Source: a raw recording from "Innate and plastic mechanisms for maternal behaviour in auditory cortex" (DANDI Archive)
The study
Virgin female mice can learn to retrieve isolated, calling pups while co-housed with a mother and litter. The authors image calcium in excitatory or inhibitory neurons of the auditory cortex during pure tones, recorded pup calls and calls morphed in tempo, asking how much call sensitivity is innate and how experience and oxytocin shape it.

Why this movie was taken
It is one of many recordings from pup-naive and pup-experienced females, collected to measure responses to sounds. Here mouse EV86 (C57BL/6), a co-housed, pup-experienced virgin, is imaged in vivo in the right auditory cortex during pure tones in half-octave steps. Sound times are not stored, so changes cannot be matched to tones. Single grey panel: two-photon imaging of a calcium indicator (type not recorded) in excitatory neurons; a cell brightens as calcium rises with firing. The clip is an excerpt (raw frames 1122-1355 of 1450; about 3.9 frames per second), 232 frames over 59.14 s, with a 3-frame (0.8 s) running mean, light smoothing, fixed contrast and 1.5-fold enlargement. No motion or bleaching correction; scale not recorded; the view may be rotated or mirrored. The clip was not chosen for its content and may be uneventful.

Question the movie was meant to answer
Do excitatory neurons in the auditory cortex of a pup-experienced female change in calcium signal while tones are played, and which ones?

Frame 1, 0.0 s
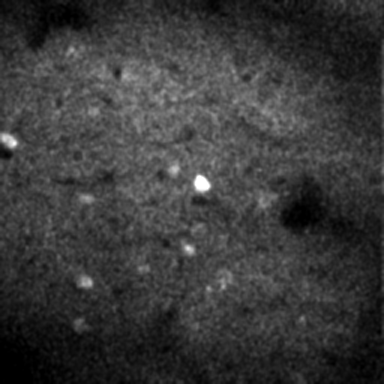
Excitatory neurons of the right auditory cortex are mostly quiet or only dimly reporting at this moment, as expected of a cortex in which, in other recordings, upper-layer pyramidal cells fire sparsely. Their cell bodies sit in a felt of dendrites and axons, the neuropil, whose indicator gives the diffuse grainy glow. Blood vessels exclude the indicator, which probably explains the large dark patch beside the field's centre and the smaller dark spots and streaks.

When thalamic and local inputs drive a pyramidal cell to spike, calcium enters through voltage-gated channels and binds the indicator; the cell brightens quickly and dims over roughly a second or more as calcium is cleared. Tones should recruit cells tuned to their frequency, and this recording probes which cells in a pup-experienced virgin do so.

One central neuron is bright enough to saturate, another shines at the tissue's edge of view, and a handful are moderately bright. A few others show faint rings, consistent with indicator kept out of the nucleus. One frame cannot separate recent firing from high resting calcium or heavy indicator expression; the uniformly filled, brightest cell may be an overexpressing one. Only changes over time will tell, and its saturation may hide further rises.

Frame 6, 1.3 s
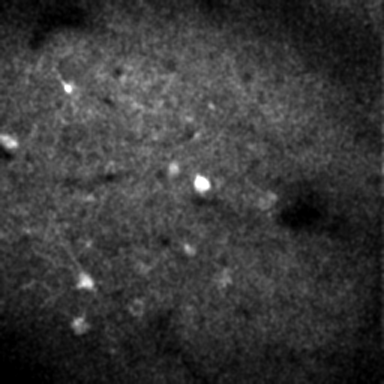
Several excitatory neurons fire almost together, and calcium climbs in their cell bodies and dendrites. Between 0.8 and 1.3 s a compact cell with a thin process lights up from neuropil level in the upper-left cortex. The lower-left neuron brightens by more than half and a long dendrite appears from its soma. Its neighbour below doubles its signal and a faint ring-shaped cell emerges nearby, the ring being indicator kept out of the nucleus.

Soma and dendrite rising together is what spikes back-propagating into the dendrite would produce, as known in pyramidal cells. The vessel shadows keep their pattern, so a change of depth is a poor explanation, although a shift of a micrometre or so could help to show or hide the thinnest processes. The shared timing suggests a common drive, either a sound or an internal population burst; without sound times the two cannot be told apart. Meanwhile a small cell below the central neuron dims, probably clearing calcium from earlier firing. The central neuron stays saturated, so further rises would be hidden.

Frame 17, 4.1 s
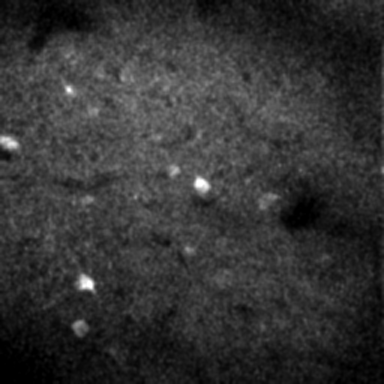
The neurons that have just fired hold their calcium high and then begin to clear it at different rates. The upper-left cell peaks near 1.8 s, stays bright to about 3.6 s and has lost roughly 40% of its signal by 4.1 s, its process nearly gone. A fast rise followed by a decline over seconds fits a burst of spikes and calcium clearance; the apparent shrinkage to a spot is expected as a clipped profile dims. The cell below the lower-left neuron peaks near 2.0 s and then loses over 40% of its signal.

The lower-left neuron stays saturated through 4.1 s while its dendrite fades, as a thin process with much surface for its volume can clear calcium faster than a soma. Fine neurites, probably dendrites or axons, light briefly in the upper cortex around 2.3 s, one lasting to about 3.6 s. The vessel shadows hold their pattern, so these look like brief calcium events, although a slight change of focus could affect the thinnest processes. No tone can be assigned.

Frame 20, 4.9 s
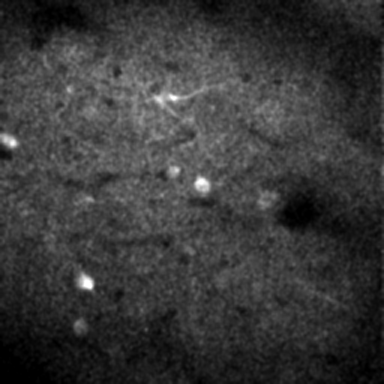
A dendrite of an excitatory neuron probably fires a local or back-propagated calcium event. It is barely visible at 4.4 s; by 4.9 s a branch point with two bright knots, a long curving process and a shorter oblique branch all shine together. A rise within about half a second that follows the branches fits calcium entering along a dendrite. The parent soma is not identifiable, so a dendritic spike and a spike arriving from an unseen soma remain equally possible.

The surrounding neuropil brightens at the same moment across the whole field, by about a tenth from its low at 4.1 s. In other cortex such signals reflect pooled activity of many axons and dendrites and are coherent over at least 200 µm (PMC5519560). So the dendrite is probably taking part in a brief population event, driven by a sound or from within the cortex. Vessel shadows do not change, which speaks against a new depth. The upper-left cell and the cell below the lower-left neuron keep dimming, as calcium clearance would look; the central neuron is slightly less saturated.

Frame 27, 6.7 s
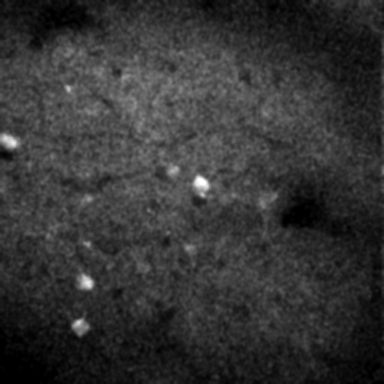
The branched dendrite clears its calcium, and two cells that had been dimming fire again. The branch falls to half within about 0.8 s and is almost gone by 5.6 s, as expected of a thin process, while the neuropil returns towards its earlier level. Vessel shadows elsewhere keep their pattern, so the branch has probably not been carried out of the imaging plane.

The upper-left cell, nearly spent at 5.4 s, doubles its signal by 5.9 s and then declines again, a second and smaller transient. The cell below the lower-left neuron more than doubles between 5.4 and 6.1 s, then roughly holds. The lower-left neuron dims slowly over the same time, as if clearing calcium from its earlier burst. Neighbours moving in opposite directions are easier to explain by separate firing than by focus. The central neuron regains brightness and a small bright protrusion appears against its lower edge, which could be its own dendrite or another process filling with calcium. No tone can be assigned.

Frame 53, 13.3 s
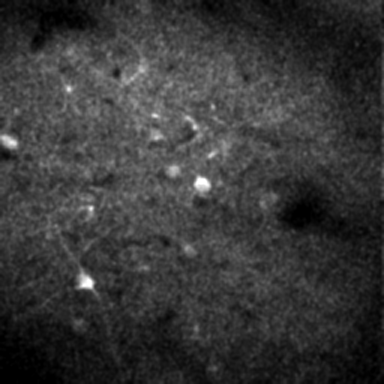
Different neurons fire and fall silent in turn, ending with a joint event in which the lower-left neuron's dendrites fill with calcium. The cell below it peaks again near 7.9 s and then declines for good. The lower-left neuron itself fades steadily to a faint patch by about 10.5 s, the slow clearance expected after a long burst. A soma beneath the central neuron brightens around 8.7 s and is lost by 10 s. Near 10 s the neuropil brightens and a ring-shaped cell beside the left-edge neuron flashes, while the central neuron drops below saturation.

From 11.5 s the lower-left neuron rises again, and by 13.3 s it is saturated with processes on several sides, as back-propagating spikes would show in a pyramidal cell. Curved and branched neurites in the upper cortex light with it, the upper-left cell and the small cell above the central pair rise modestly, and the neuropil peaks. That coincidence suggests shared drive. The large vessel and dark streaks hold their pattern, so a sweep through depth is unlikely, though small shifts may contribute near 10 s. No tone can be assigned.

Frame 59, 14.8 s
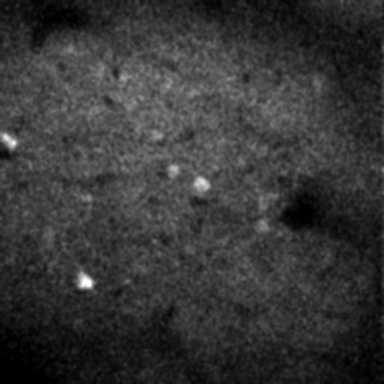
The joint event subsides from the thinnest processes first, as calcium clearance would predict. The curved and branched neurites in the upper cortex hold to about 13.6 s and mostly fade by 14.1 s. The lower-left neuron loses its processes over the next few tenths of a second, yet its soma stays saturated to 14.8 s: a thin dendrite has more membrane per volume to pump calcium out, and the soma may also still be firing. The upper-left cell falls by more than half by 14.3 s.

The vessel shadows keep their pattern over this second and a half, so slipping out of the imaging plane is not needed, although a small shift could hasten the loss of the finest processes. The central neuron dims by about a quarter while its neighbour holds nearly steady, which fits a modest calcium decline in that cell. A faint, probable soma emerges beside the large vessel from 14.3 s, a possible small rise. Without sound times, none of this can be tied to a tone.

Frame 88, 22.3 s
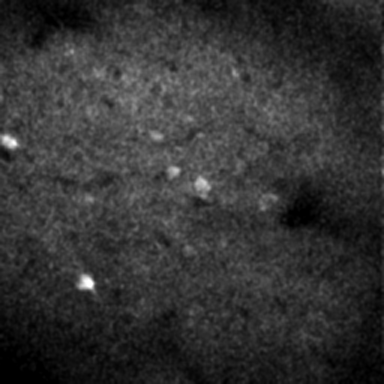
A small excitatory neuron just above the central pair shows a clear calcium transient. It is barely above the neuropil until about 19.2 s, doubles by 20.2 s, is brightest at 21.0–21.5 s and has lost half its signal by 22.3 s. Its dim neighbour holds nearly steady and the vessels keep their pattern, so a burst of spikes followed by clearance fits best, though nothing ties it to a tone.

Other cells fire on their own schedules. A small cell between the lower-left neuron and the left vascular streak flashes near 19.2 s. The lower-left neuron dims gradually to about 19.7 s, then rises to saturation by 21.8 s, with a trace of its dendrite. Short neurites below the central pair light at 15.4–15.9 s and again, in the same places, at 21.5–22.0 s, as repeated use of the same processes would look. The central neuron falls to less than half of its earlier brightness by 19.7 s and stays low, and a thin bright bar flashes under it near 21.8 s. One of two faint bodies beside the large vessel is gone by 16.1 s, and the other shows as a ring.

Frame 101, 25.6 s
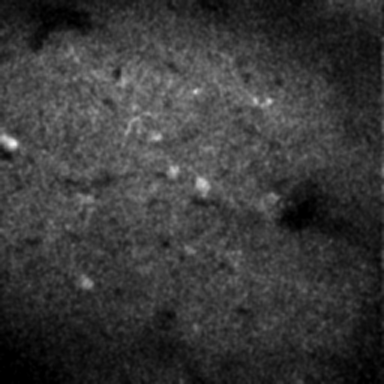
The small excitatory neuron above the central pair fires again, which strengthens its case as a truly active cell. It rises from about 22.8 s, peaks at 24.6 s and has lost half of its signal by 25.6 s. This second peak comes about 3.5 s after the first. The soma keeps its place, its dim central neighbour changes little and the vessels hold their pattern, as expected of a calcium rise and clearance in one cell. Repetition alone does not make it a tone response.

The lower-left neuron falls by about half between 21.8 and 24.1 s and then stays low, which fits clearance after its own burst. The small cell near the left vascular streak flashes once more at 23.6 s. The central neuron remains at its low level. From about 24.6 s the neuropil starts to brighten across the field, and at 25.1–25.6 s a curved neurite appears near the small active cell, with bright knots farther right. Its place differs from that of the neurites seen near 13.3 s, so it is probably another dendrite or axon being recruited as a wider event begins.

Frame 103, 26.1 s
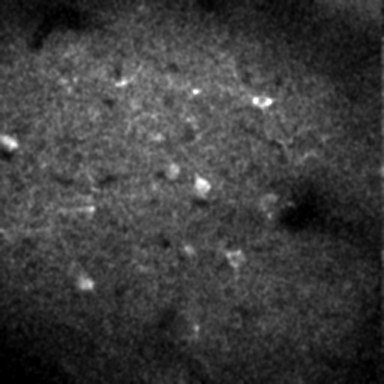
The cortical network enters its broadest burst so far, with somata, dendrites and neuropil filling with calcium within half a second. The neuropil brightens throughout the field, reaching about 12% above its usual level by 26.1 s. A three-cornered soma with a dark centre, its nucleus probably excluding the indicator, emerges in the lower cortex. Fine neurites light above the large vessel, and the curved upper neurite active near 13.3 s lights again in the same place. Where only a faint cell lay between the lower-left neuron and the left vascular streak, a bright spot with a straight process appears.

The knots in the upper right join into a small ring, perhaps the edge of a soma around its nucleus. The central neuron climbs steeply from the low level it had held since 19.7 s. The vessel map remains intact, so common excitatory drive is the better explanation; a small movement may add to it. A tone, a spontaneous population event or a change in arousal could each supply that drive. The small active neuron stays faint, so not every cell joins.

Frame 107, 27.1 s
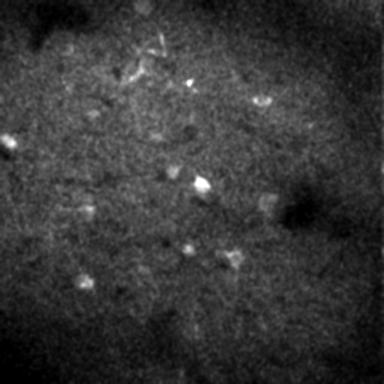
The population burst crests and then unwinds, with thin processes fading before cell bodies. The neuropil peaks at 26.4 s, about 14% above its usual level, and has lost most of that rise by 27.1 s. The upper-right ring and the fine neurites above the large vessel fade from 26.4–26.6 s, as does the straight process near the left vascular streak. The curved neurite and an angular one beyond it brighten to about 26.9 s.

In the upper cortex two small bright spots peak one after the other, at 26.4 and 27.1 s. Each stays in its place, so they may be separate neurites, or two points on one dendrite filling in sequence. Somata lag: the three-cornered neuron and a small cell beside it are still brightening, and the central neuron returns to saturation, roughly doubling within about a second. The lower-left neuron joins with a short peak at 26.4 s. A depth drift of about a micrometre could contribute, because the vessel map is slightly less exact here, but it would not make fixed spots rise and fall in turn. The small active neuron stays faint.

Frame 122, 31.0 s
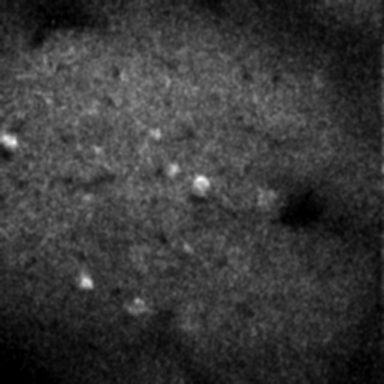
The small excitatory neuron above the central pair fires a third time. Its soma is faint at 27.6 s, slightly brighter at 28.4 s, strongly bright at 29.2 s, then falls to half by 30.2–31.0 s. This fits a burst of spikes followed by calcium clearance, and its dim neighbour barely changes. The peaks are now about 3.5 and 4.7 s apart, which could reflect spontaneous bursts or repeated sounds; nothing here can tell them apart.

The earlier population burst finishes clearing: the upper neurites have mostly faded by 28.4 s, and the three-cornered soma, which peaked at 27.6 s, is nearly gone by 29.2 s. A smaller network event follows near 30.2 s, when the neuropil brightens by about 6%. The upper-right ring lights again at 30.0 s, and the lower-left neuron peaks with thin processes, as back-propagating spikes would show. A ring-like soma beyond that neuron then peaks at 31.0 s. The central neuron dims after 29.2 s. Vessels hold their pattern throughout, so firing and clearance explain these changes better than a shift in depth.

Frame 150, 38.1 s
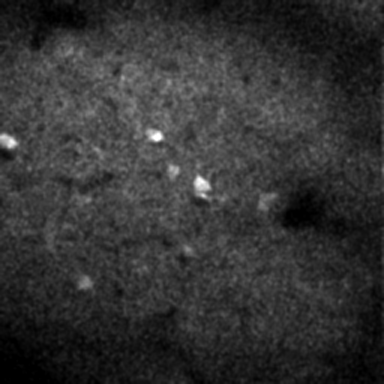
The small excitatory neuron above the central pair fires a fourth time, now as one of the brightest cells in the field. After 31.0 s its soma sinks nearly to neuropil level and stays there until 37.6 s, then quadruples its signal by 38.1 s, a rise of about half a second. Its dim neighbour changes little and the vessels keep their pattern, so a strong burst of spikes fits much better than refocusing. The roughly 9 s since the last peak breaks the earlier 3.5 and 4.7 s spacing, which argues against a regular rhythm but not against responses to particular tones.

The rest of the network is relatively quiet, with the neuropil near its lowest level from about 33 to 37 s. The lower-left neuron loses over half of its signal between 34.6 and 36.9 s, probably by calcium clearance. The ring-like soma beyond it is lost by 32.3 s, as its own transient would end. A short bright structure farther left, a dendrite fragment or the tip of a small soma, flashes near 31.7 s and again, in the same place, near 36.9 s.

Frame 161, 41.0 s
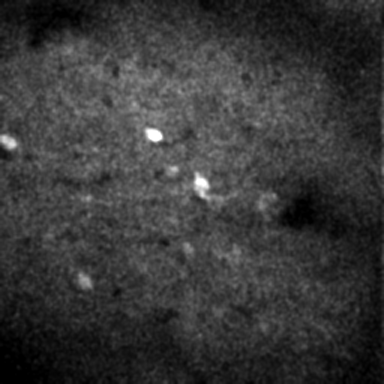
The small excitatory neuron above the central pair keeps firing, holding its calcium high instead of clearing it as after its earlier peaks. Its soma stays bright from 38.1 to 41.0 s, with only a slight dip around 39.9–40.5 s before it looks larger and fully saturated. Earlier peaks had lost half of their signal within about a second, so repeated bursts are likely; clipping hides the individual peaks. Sustained activity does not identify a tone.

Other cells become active alongside it, while the vessels keep their pattern. The lower-left neuron rises more than twofold to a peak near 39.9 s and then dims. The three-cornered soma returns from 38.7 s and has mostly faded by 40.5 s, and the central neuron regains saturation near 39.2 s. The neuropil rises slightly at 39.2 s and more clearly towards 41.0 s, most of all in the lower cortex, so these cells probably share some of their drive. By 41.0 s a thin process lights up beneath the central neuron and runs towards the ring-like soma beside the large vessel; it may be its dendrite or belong to a neighbouring cell.

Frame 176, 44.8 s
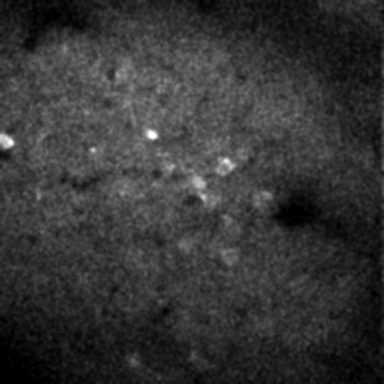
The cortex slips abruptly between about 44.3 and 44.8 s, the first clear movement of the recording, probably from body movement. The tissue shifts sideways by about a third of a soma's width and the vessel map itself changes, which it had not done during the earlier firing. This is what real displacement looks like here, and its contrast with those earlier, stable moments supports reading them as calcium.

Until then the small active neuron above the central pair stayed saturated, so repeated bursts probably kept its calcium high. Its shrinkage to a spot by 44.8 s cannot be read as clearance, because the central neuron and its dim neighbour dim too and a ring-shaped soma emerges nearby. The lower-left neuron, already fading since 41 s, is lost. Before the slip, several neighbours were active: the three-cornered soma peaked near 43 s, and the process below the central neuron brightened into a short bar, visibly separate by 43.0 s and joined to a faint angular body. It probably belongs to that other cell, firing beside the central one. No tone can be assigned.

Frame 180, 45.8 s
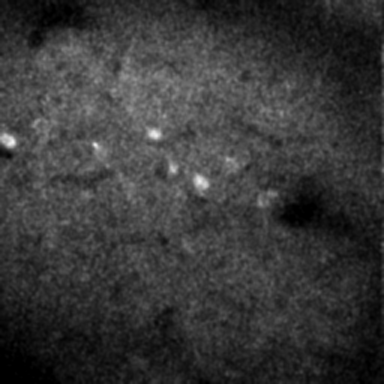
The cortex slides partly back towards its earlier position over about half a second, after being farthest out near 45.1 s, so the exchange of bright cells is weak evidence of firing. The ring-shaped soma keeps its dark centre and bright upper knot until 45.3 s, then fades and is nearly gone by 45.8 s. Over that same half second the central neuron brightens into a compact oval, the bar below it disappears and the dark, perhaps capillary gap there changes shape. Faint somata in the lower cortex also vanish, while a small wedge-shaped cell emerges farther left. Opposite changes in neighbouring cells, with the vessel map recovering at the same time, fit new sections better than calcium, although a rise in the central neuron could contribute.

The small active neuron above these cells loses about 40% of its signal between 44.8 and 45.3 s and regains some of it by 45.8 s. Because it follows the movement, most of this dip is probably a change of section, with calcium still high. No tone response can be assigned.

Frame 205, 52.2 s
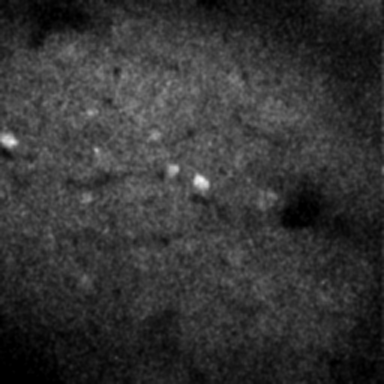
The small active neuron above the central pair ends its long bout of firing and clears its calcium. It returns to saturation by 46.9–48.0 s as the tissue settles, is still bright at 49.2 s, then loses half of that signal by 50.2 s and leaves a faint remnant by 52.2 s. The central neuron stays bright and their dim neighbour holds nearly steady, so clearance fits this drop better than focus.

Two network events stand out, each raising the neuropil by about 11%. Near 46.3 s, just after the slip, a cell near the left edge flashes, the wedge-shaped, bright-tipped cell reaches its peak by 46.8 s, and a soma lights at the upper tissue edge. Displacement may help to reveal them, but the left cell fades while the tissue is still displaced, so calcium is probably involved. Near 50.9 s the branched dendrite active at 4.9 s lights again in the same place and fades within a second, with the three-cornered soma, while the vessel map is back to normal. The lower-left neuron also returns, peaking at 49.2 s at less than half of its earlier strength. No tone can be assigned.

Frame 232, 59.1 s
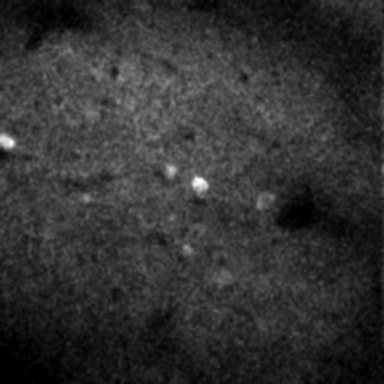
The small active neuron above the central pair becomes largely quiet after clearing its calcium. Its remnant sinks close to neuropil level by 53.3 s, shows a weak, brief rise at 55.0 s, about half the size of its first transients, and is indistinct by 57.9–59.1 s. The lower-left neuron declines to neuropil level over the same period. The central neuron stays bright apart from one dip and the vessels remain recognisable, so these losses fit falling activity, although slow tissue drift may add to them.

Activity passes to other cells. A ring-shaped soma beside the left-edge neuron flashes at 55.8–56.3 s with a rise in the neuropil, as a cell near the upper edge brightens and the central neuron dips. Nearly the same combination appeared near 10 s, so either a small group of cells is recruited together or the tissue briefly revisits a slightly different depth. At 57.1–57.9 s a soma in the lower cortex lights up with fine, probably dendritic processes, which are lost by 59.1 s while the soma stays dimly visible. Spikes back-propagating from that soma would look like this. None of these events can be tied to a tone.

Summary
Excitatory neurons report firing through calcium: spikes open voltage-gated channels, calcium binds the indicator, and the cell brightens, then dims as calcium is cleared. Over this minute a changing minority of auditory cortex neurons and dendrites fired. The clearest is a small neuron above the central pair: brief transients peaked at about 21.2, 24.6 and 29.2 s, then it rose within half a second at 38 s, stayed high for about 11 s and cleared between 49.2 and 50.2 s. The lower-left neuron fired repeatedly, lighting its dendrites at 1.3, 13.3 and 30 s, with weaker peaks as the minute went on. The upper-left cell, the cell below the lower-left neuron, the three-cornered soma and a bright-tipped cell also showed transients. A branched dendrite lit for about a second at 4.9 s and again at 50.9 s.

Many events coincided with brightening of the whole neuropil, notably near 4.9, 13.3, 26.4, 30.2, 41.0, 46.1 and 50.9 s, by about 5–14%. This suggests bursts of shared network input. The vessel map stayed nearly unchanged except at 44.3–46 s, when the cortex visibly slipped, with a slow settling afterwards. Movement therefore explains changes there, but small depth shifts can only be a contributor elsewhere.

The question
Yes in part: several excitatory neurons change their calcium signal during the tone session. The small cell above the central pair and the lower-left neuron are the clearest, followed by the upper-left cell, the cell below the lower-left neuron, the three-cornered soma and the bright-tipped cell. The dim neighbour of the central neuron and the cell at the left edge change much less. The central neuron also varies, falling to less than half between 9 and 20 s and roughly doubling again at 26 s, although clipping hides its upper range. Whether any change is a response to tones cannot be answered, because sound times are missing. The irregular peaks fit spontaneous firing or preference for certain tones equally well.

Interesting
1. The burst at 26.4 s recruited neuropil, thin neurites and several somata within about a second, and fine processes faded before cell bodies. In other cortex, neuropil signals are coherent over at least 200 µm and depend on brain state (PMC5519560). A tone, arousal or an internal event could have driven it. I am fairly sure of the shared event and unsure of its cause. Tone times, pupil tracking and a calcium-independent label would test it.

2. The small active neuron went from brief transients to about 11 s of high calcium, then near silence. In other mice trained on a sound, a sparse set of upper-layer auditory neurons answers it with prolonged bursts (PMC7459331); whether this cell is of that kind is a guess. It may equally be spontaneous. I am confident of the activity only. Repeated tones with known times would decide.

3. The central neuron looks filled, without the dark nucleus seen in the three-cornered soma at 26.1 s. In other work, indicator accumulating in the nucleus goes with overexpression and disturbed calcium signalling (PMC5904127); an off-centre section is the alternative. Its large swings show that it still reports calcium or changes section. Confidence is low. Unclipped z-stacks and nuclear staining would test this.

